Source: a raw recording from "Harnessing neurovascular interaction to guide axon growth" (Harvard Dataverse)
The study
The authors grow microvessels from human brain endothelial cells (hCMEC/D3, unlabelled) and GFP-labelled human brain pericytes in collagen/hyaluronan gels, for use as axon guides in spinal cord repair. No neurons or axons are described in this assay.

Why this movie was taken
It is one of several stage positions recorded in a barrier assay, in which 4-kDa FITC-dextran is perfused through the gel, outside the vessels, with or without thrombin. The file name gives a high-hyaluronan gel and static culture (read as grown without flow), and names no thrombin. Cells and dye are inferred from the paper, as is culture day 5. Grey is 488 nm fluorescence: GFP (bright cells) and dextran (diffuse) share this channel, and cells or lumens that exclude dye look dark. Single confocal plane, 39 frames, 92.7 s apart, 0 to 58.7 min; 0.82 µm per pixel before shrinking from 1024 to 768 px. Time 0 is the first frame; perfusion onset and pump rate are unrecorded. Smoothed, fixed contrast, gamma 0.7, not registered, so drift can move cells or take them out of the plane. Fields may overlap, and a field need not contain a lumen.

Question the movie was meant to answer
How does dextran fluorescence outside and inside any microvessel lumens in this field change over time?

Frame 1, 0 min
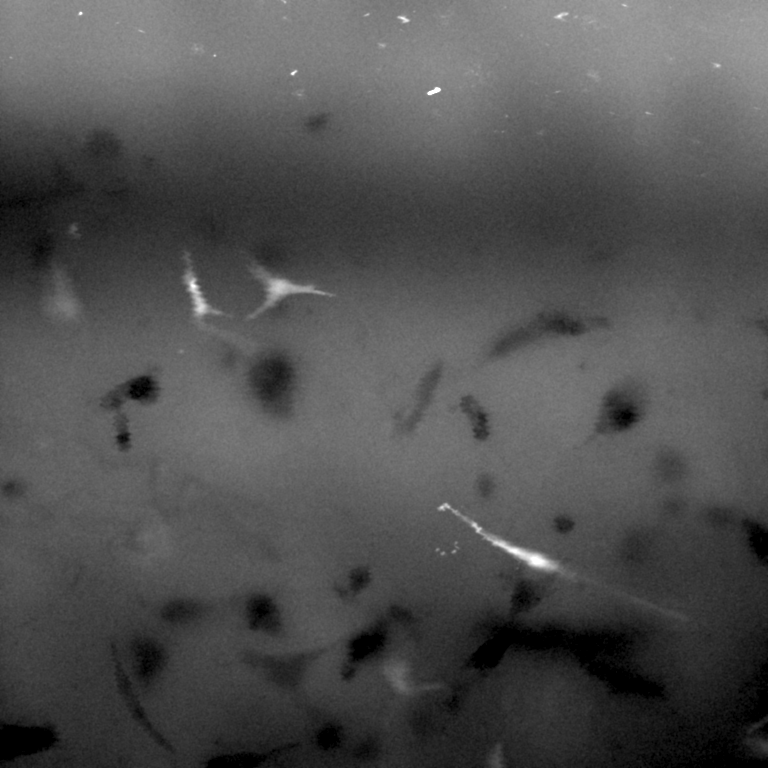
Human brain endothelial cells and GFP-labelled pericytes share a collagen/hyaluronan gel here. In such cultures the endothelial cells assemble into cords that can hollow into tubes, while pericytes extend processes along them and help stabilise the wall. In brain endothelium, tight junctions restrict passage between cells; thrombin, not named for this field, typically opens junctions by driving actomyosin contraction. The assay asks whether 4-kDa dextran, small enough to diffuse readily through a hydrated gel, gets from the matrix into any lumen.

Dextran has probably already entered the gel: diffuse signal surrounds the cells, strongest in a band along one edge, perhaps the dye supply, and weaker toward the opposite side. A darker strip separates that band from the cell-bearing gel; it could be a gel boundary or uneven illumination. Pericytes are well spread, one spindle-shaped with long thin processes and two others near the strip, one of them clearly branched. Unlabelled cells, probably mostly endothelial, exclude dye as rounded or elongated silhouettes. The large branched dark structure below the spindle-shaped pericyte is the best candidate for a microvessel, but one plane cannot distinguish a dye-free lumen from a solid cord. Its darkness alone therefore does not prove an intact barrier; filling over time will be more informative.

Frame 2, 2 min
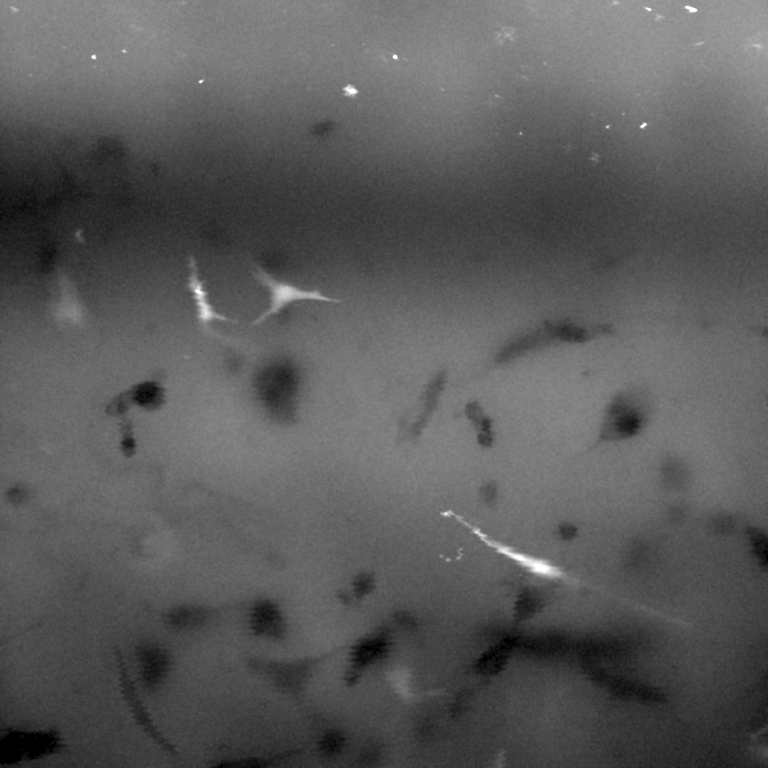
Dextran is spreading into the cell-bearing gel. In this one interval the matrix around the branched structure brightens by well over half, the middle of the gel by about a sixth and the strongest band not at all, as expected if dye is moving down its gradient. Free diffusion would carry a 4-kDa dextran only roughly 100-200 µm in a minute and a half, so the gain some 600 µm from that band probably comes from dye that had already entered or is carried by the perfusion, though one interval cannot exclude a focus shift.

The bright specks in the strongest band have all rearranged while the cells keep their pattern. They are probably particles carried in liquid, which strengthens the reading of that band as the dye reservoir beside the gel.

The branched structure has also lightened, but together with its surroundings. Dye above or below the plane could cause this, so it is not evidence of a leaking wall. The pericytes keep their shapes and processes and shift by 7-9 µm along with the unlabelled cells, which rules against migration. Cells at three companion stage positions shift only about 3-6 µm, so the gel is probably moving within its chamber, because stage drift alone would shift every position equally.

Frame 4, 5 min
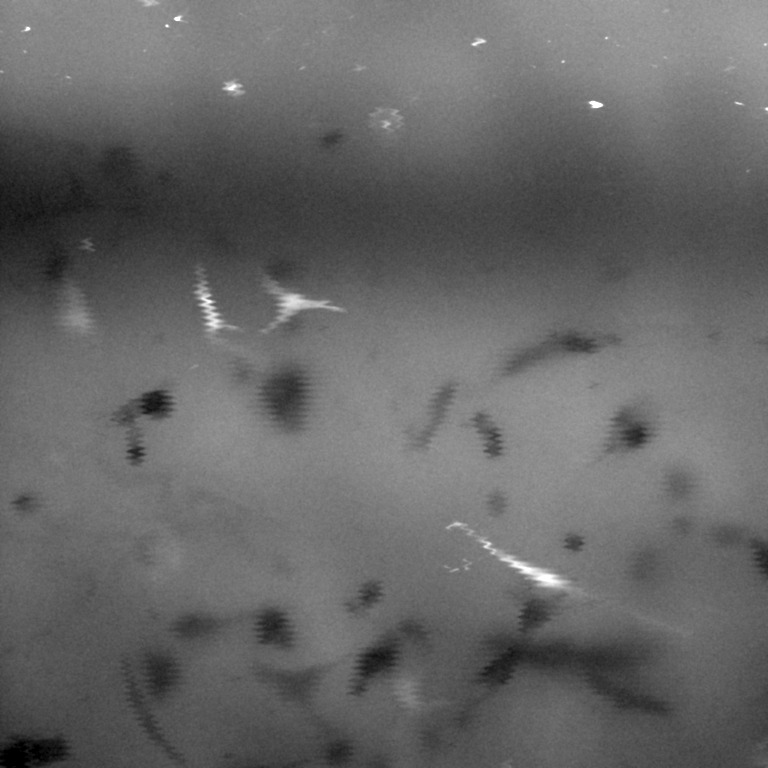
Dextran is still moving down its gradient through the matrix. Brightening is clearest in the deeper gel around the branched structure and the spindle-shaped pericyte, where the signal rises by roughly half, while the reservoir band gains only a few per cent and the gel nearer it about an eighth. This uneven, continued rise fits dye spreading better than the focus shift left open earlier. At typical hydrogel diffusivities, 4-kDa dextran would need tens of minutes to even out over several hundred micrometres, so a lingering gradient is expected.

The branched structure lightens as well but remains darker than the matrix beside it. Its broad limb is blurred, so dye above or below the plane may account for the lightening; no sharply bounded lumen is filling.

The pericytes keep their arrangement and main processes as all the cells shift together by roughly 12-15 µm, again more than at companion positions, which favours movement of the gel. Their serrated outlines, stronger than before and shared by the unlabelled cells, reflect vibration during scanning rather than ruffling or contraction.

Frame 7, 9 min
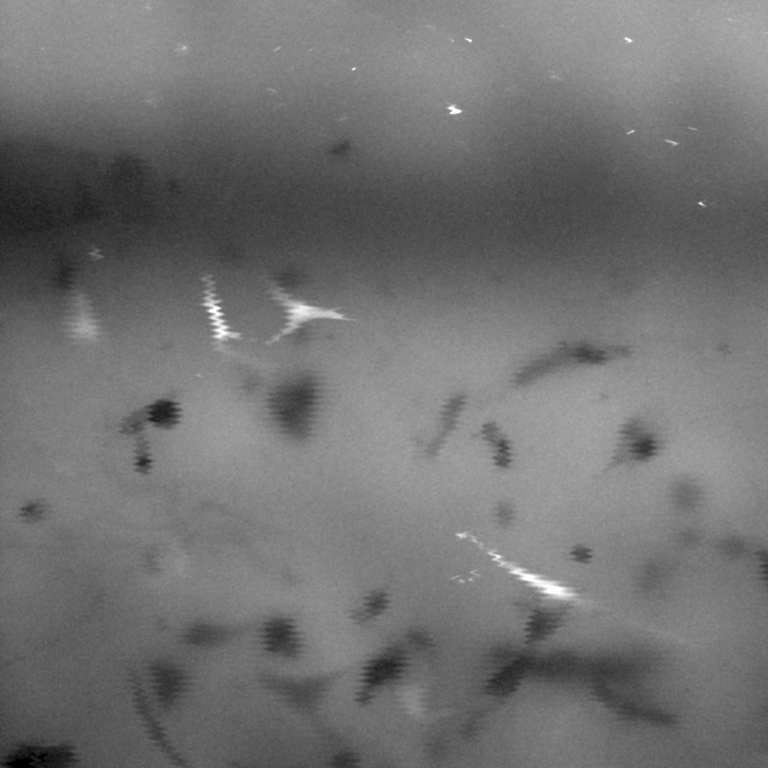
Dextran keeps entering the gel, though the deepest part now gains more slowly, as expected when the gradient driving diffusion flattens. The matrix around the branched structure still brightens by about a quarter. The nearer gel gains around 17% and the reservoir about 8%, its first clear rise, so the dye concentration in the supply is probably still building up. Particles in the reservoir keep being replaced, so liquid there is moving; some are drawn into short streaks, which flow or vibration could produce.

The branched structure stays darker than the matrix, with no dye-filled channel appearing inside. When vibration briefly eased around 6 min, its near limb and the unlabelled body beside the pericyte resolved as tapered, cell-like shapes that nearly meet. This favours endothelial cells joined in a cord there over an open lumen, although the broad limb remains too blurred to judge. Without a lumen, exclusion here would report intact cell membranes rather than tight-junction barrier function.

The spindle-shaped pericyte was smooth at that moment while a pericyte nearer the reservoir was still serrated in the same scan. This supports vibration that stopped partway through the scan as the cause. Otherwise all cells move together by about 12-17 µm, with no visible retraction or migration.

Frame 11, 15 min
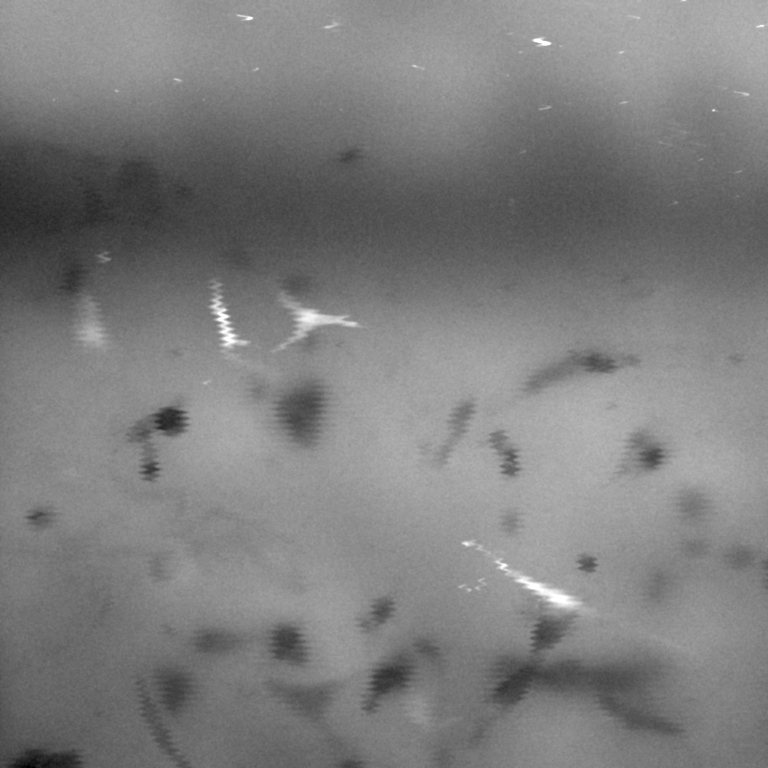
Dextran is still accumulating throughout the field and has not reached a steady level. Between 9 and 15 min the matrix around the branched structure brightens by about a fifth, and the reservoir, nearer gel and middle of the gel by about 11-14%. The deepest matrix has now reached roughly 80% of the reservoir's brightness, against 10% at the start. With the gradient largely flattened, the rise shared by gel and reservoir suggests that a strengthening supply, as well as spread through the gel, now sets the pace. Uneven illumination and dye outside the plane prevent a reading as concentrations. Streaking particles keep being replaced, so the reservoir liquid is still moving.

When vibration eased again at about 11-12 min, the unlabelled body beside the spindle-shaped pericyte and the near limb again resolved as two tapered shapes meeting at a narrow neck. This repeat strengthens the reading of cells in a cord. The body lies right against the pericyte, an arrangement that would suit pericyte-endothelial contact, though one plane cannot show that the membranes touch.

No dye-filled lumen appears, and the dark cells still exclude dextran, as intact membranes would. Pericyte processes neither extend nor retract; all cells move together by roughly 8-13 µm.

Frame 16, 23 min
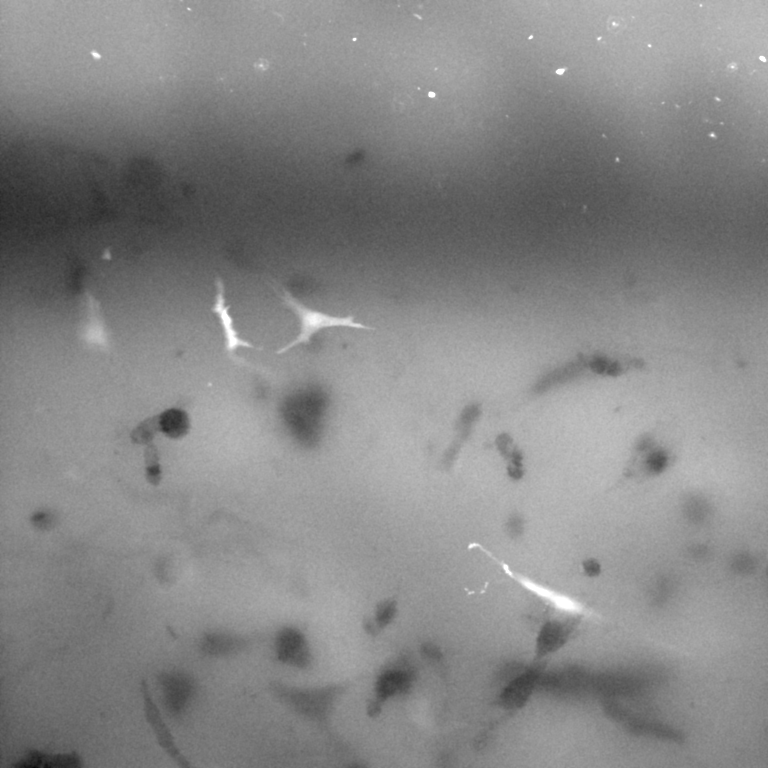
Dextran continues to build up, more slowly: between 15 and 23 min the reservoir gains about 7%, the nearer and middle gel about 10%, and the deeper matrix 13-17%. Gel and reservoir still rise together, so supply is probably still increasing while the remaining gradient fades.

From about 19 min the reservoir particles are compact spots instead of streaks, and the cells' serration vanishes at the same time. A paused or slowed pump could explain both. The earlier streaks may therefore partly reflect vibration, making them weaker evidence of flow, although the particles still rearrange between frames. Dye keeps rising through the calm.

The calm now lasts several frames, and the unlabelled body beside the spindle-shaped pericyte and the near limb keep resolving as two tapered cells meeting at a neck, the lower one trailing a thin process. That further supports a cord of cells over a lumen there. Other dark cells resolve as smooth spheres or short lobed chains, probably rounded or clustered cells not yet built into vessels.

No bounded lumen fills, so barrier function remains untested here. Pericyte processes hold their shape; all cells move together by about 3-7 µm, so the gel is slowing after being carried about 50 µm from its starting position.

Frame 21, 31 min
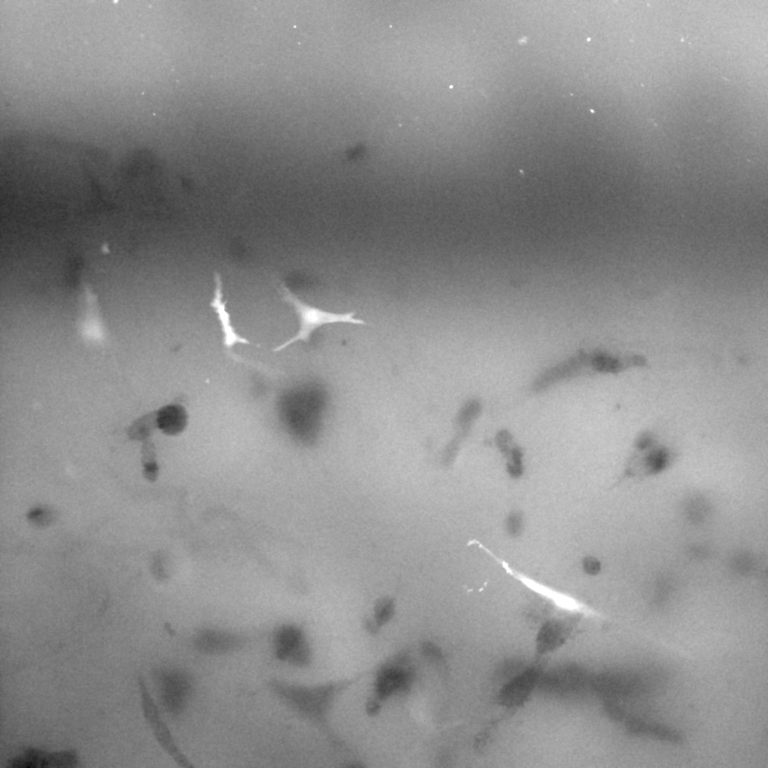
Dextran is still rising, though gently: reservoir, nearer gel and middle gel each gain about 6-8% between 23 and 31 min and the deeper matrix up to about 12%, a monotonic change rather than flicker. Particles in the reservoir still rearrange and are sparser by 31 min, while the dye signal goes up, so particle number is a poor guide to dextran supply.

The darker strip contains dark cell-like bodies that travel with the gel, and occasional particles also appear there. The strip itself has stayed in place while the cells were carried about 50 µm. It is therefore probably a shadow cast by something fixed in the chamber, with gel beneath it, rather than an edge of the gel; the true gel boundary is not resolved.

The earlier movement has reversed. Cells near the reservoir shift by about 3-5 µm toward it, whereas those around the branched structure move only 1-3 µm. This unequal return, a stretch of a few tenths of a per cent, suggests slight gel swelling or relaxation better than stage drift alone.

Several deep unlabelled cells show sharper tapered ends, probably from a small focus change rather than growth. The pericytes keep their processes, and no lumen fills, so barrier function remains untested here.

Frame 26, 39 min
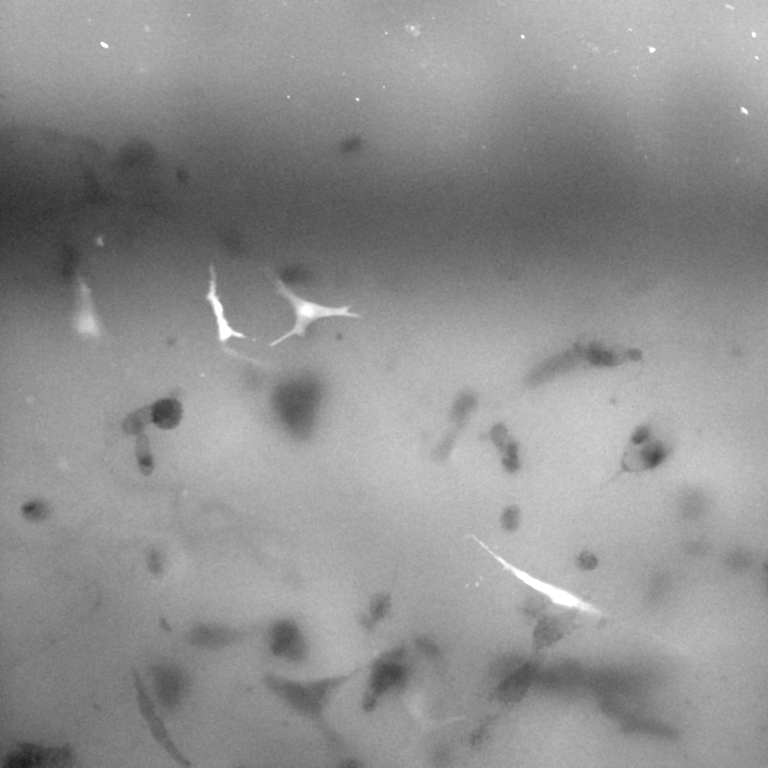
Dextran is now approaching a plateau: the reservoir and nearer gel gain only about 1% between 31 and 39 min, while the deeper matrix still creeps up by about 3-7%, closing the last of its gap. Reservoir particles are plentiful again, so their scarcity at 31 min was temporary. Most are compact, as expected with little vibration, and they still change places between frames.

The spindle-shaped pericyte's hooked tip and the beaded fragments beside it fade gradually. Fine-process retraction is possible, but nearby unlabelled cells change texture too, so the plane has probably shifted in depth. The two tapered cells below it look paler inside with thin darker edges; focus could produce this, so it does not establish dye entry.

In a mid-gel cell cluster between the spindle-shaped pericyte and the reservoir, a rounded compartment becomes better defined by a thin rim. It is about four-fifths as bright as the matrix outside and has been so since at least 23 min. It could be gel enclosed between cells or a vacuole, a known lumen precursor (PMC5598984); nothing shows it filling.

Cells near the reservoir again shift toward it more (about 9 µm) than the spindle-shaped pericyte (about 7 µm) and the cells below it (about 6 µm), supporting slight gel stretching, about half a per cent, on top of bulk movement.

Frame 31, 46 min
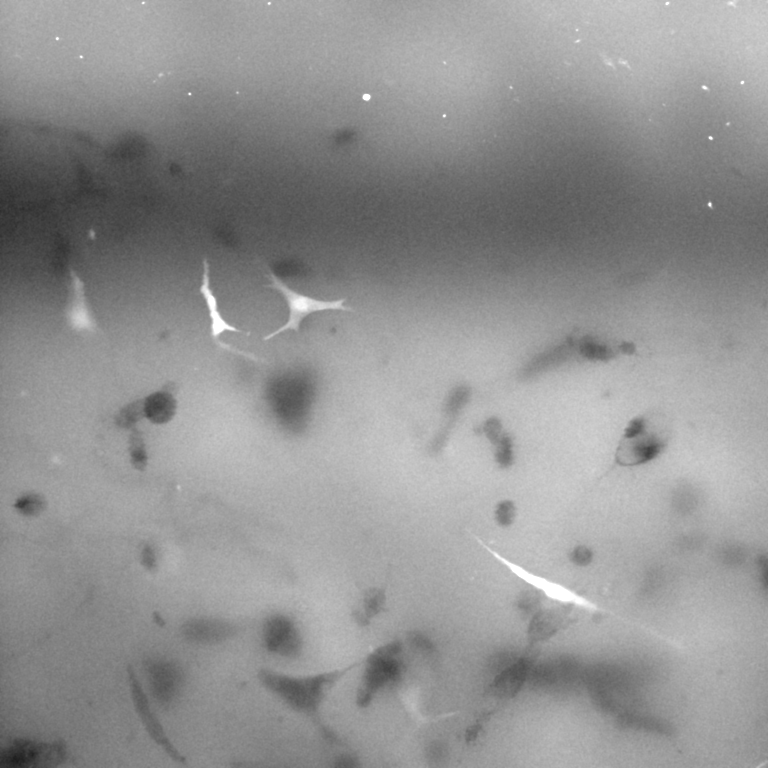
Dextran has nearly levelled: the reservoir gains about 2% between 39 and 46 min and the deep matrix 4-6%, so that the deepest gel now matches the reservoir in brightness. Little visible gradient is left to drive further spread, although shading prevents a claim of equal concentrations. Reservoir particles keep rearranging, and one now lies over the darker strip, so liquid may extend there, above or beside the gel.

The spindle-shaped pericyte's upper tip and the beaded fragments beside it fade further, while the long thin process at its opposite end becomes clearer. A faint L-shaped GFP-positive process among the deep cells also sharpens again; it was visible at 0 min and had blurred since. A shift of the focal plane explains this return, and the fading, better than the retraction left open earlier.

In the mid-gel cluster, the rounded compartment now has a crisper thin rim but stays about four-fifths as bright as the matrix. If it is a lumen or vacuole, dye was probably already inside; gel enclosed between cells, or cut by this plane, would look the same. No filling is seen, so barrier function remains untested.

All cells move together, by about 9-10 µm near the reservoir and 7-9 µm deeper, so the slight stretching continues.

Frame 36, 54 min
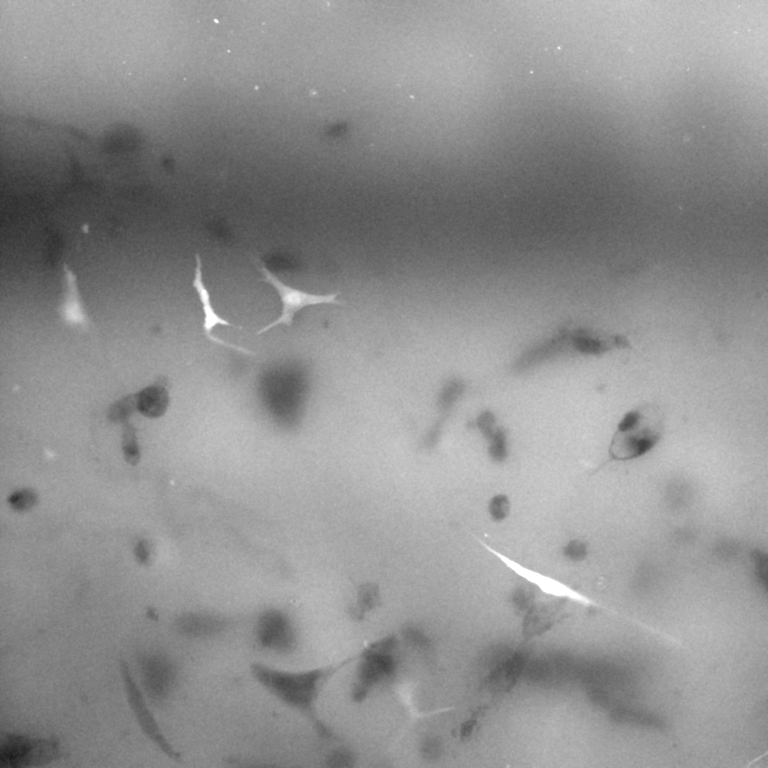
Dextran in the gel has reached a plateau: the reservoir and deep matrix change by no more than 1-2% between 46 and 54 min, with no upward trend left. Particle numbers in the reservoir rise and fall between frames, so liquid there still moves, but the dye signal does not follow them.

In the mid-gel cluster, the rim sharpens further and the interior resolves as spaces between dark bodies, with the thin process that has long trailed from one end. This would suit a vacuolated endothelial cell or a small group enclosing gel. The space keeps about four-fifths of the matrix's brightness, as before, so it neither fills nor empties and barrier function remains untested here.

The L-shaped GFP-positive process gains a faint third arm, making a branched pericyte likely. Focus could reveal that arm as readily as growth could. The other pericytes hold their shapes; brief serration at 53 min is vibration, gone by 54 min.

All cells move by about 8-11 µm toward the reservoir side, those near it 1-3 µm farther than those around the branched structure. The stretch, about 0.4%, is nearly as large as in the two previous intervals, so slight gel swelling or relaxation probably continues along with the bulk movement.

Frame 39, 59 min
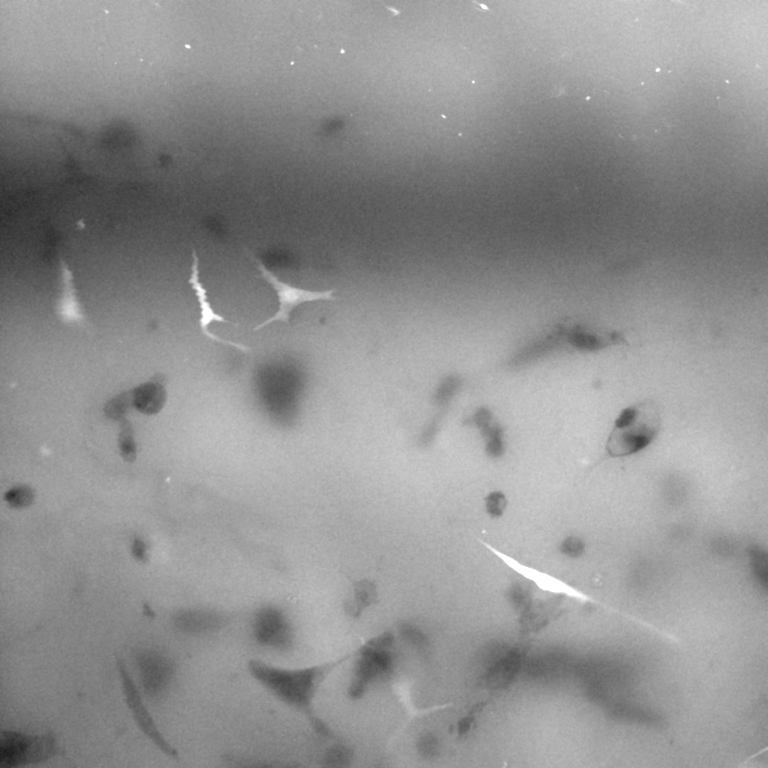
Dextran stays at its plateau: neither the reservoir band nor the deep matrix changes by more than about 2% in these last minutes. About half of the reservoir's rise and two-thirds of the gel's came in the first 15 minutes, and about 95% was complete by 40 min. The level signal since 46 min fits supply and spread in balance, though it cannot prove that concentrations are uniform.

Serrated cell outlines return at 56 and 59 min with a smooth frame between, so vibration is intermittent. Some reservoir particles are streaked while others stay compact in the same frame. Differences in liquid speed may contribute, but vibration that varies during a scan could do the same.

The mid-gel cluster keeps its dye-bright spaces, thin rim and trailing process, with no filling. The tapered cells below the spindle-shaped pericyte still exclude dye at least partly, at about three-quarters of the surrounding signal, and the broad limb is still too blurred to judge. Pericytes hold their processes, including the L-shaped cell's faint third arm, as all cells move about 4-6 µm.

Dextran thus reached the matrix, but no lumen was demonstrated to fill or to exclude it, so this field gives no verdict on endothelial barrier function.

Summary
Endothelial cells and GFP-labelled pericytes share a hydrated gel through which 4-kDa dextran can diffuse. Intact cells exclude the dye. Dextran rose continuously from 0 to about 40-46 min and then levelled. The deep matrix brightened fastest at first, going from about 10% of the reservoir's brightness at 0 min to 54% at 5 min and 78% at 15 min, consistent with dye moving down its gradient. The reservoir itself rose by about 40%, reaching half of its rise only at 15 min, so a supply that was still strengthening probably paced the later, shared rise.

Pericytes kept their spread, branched or spindle shapes throughout. Unlabelled cells near the spindle-shaped pericyte resolved from about 6 min as tapered cells nearly meeting, probably a cord. A mid-gel cluster showed dye-bright spaces inside a thin rim from about 37 min, as focus changed.

All cells moved together, roughly 45-60 µm one way by 23 min and then more than half-way back, which is not migration. Companion positions followed a similar early course with smaller shifts (about 23-44 µm by 23 min), and this field stretched by 1-2% on return. Gel displacement and slight deformation therefore fit better than stage drift alone. The darker strip stayed in place as cells passed through it, so it is probably a fixed shadow rather than the gel edge.

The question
The movie answers this partly. Outside the cells, about two-thirds of the gel's rise came by 15 min, about three-quarters by 23 min and about 95% by 40 min, with no trend from 46 to 59 min. Without calibration, and with fixed shading, this gives a trend rather than concentrations.

For lumens it gives no answer. The broad limb lightened along with its surroundings but stayed blurred, and the tapered shapes look like cells. The rimmed space held about four-fifths of the matrix's brightness from 23 to 59 min, so no filling was recorded. No lumen was shown to fill or to exclude dye, so barrier function remains untested, and this field alone has no thrombin comparison.

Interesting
1. The tapered unlabelled cell beside the pericyte rose from about 60% of the surrounding signal at 9-15 min to 73% by 46-59 min, ending pale with dark granules, while several other dark cells did not. Dextran may have entered through uptake or membrane damage, but the depth shift seen in the neighbouring pericyte, and out-of-plane dye, explain this equally well. Low confidence; test with z-stacks, a viability dye and uptake at 4 °C.

2. The mid-gel cluster encloses dye-bright spaces between dark bodies, with a trailing process. This could be vacuole-based lumen formation, known in other endothelial cultures (PMC5598984), or gel trapped between cells. The structure is clear by 46 min but its identity is uncertain. Test with z-stacks, CD31 and podocalyxin staining, and photobleaching to see whether the space exchanges with the matrix.

3. A three-armed unlabelled cell deep in the gel extends a long process toward a dark neighbour, clear at 46 and 59 min. It may be an early endothelial connection; its process was already faintly visible at 0 min, so growth is not shown. Moderate confidence in the shape, low in contact; test with VE-cadherin staining and imaging over days.

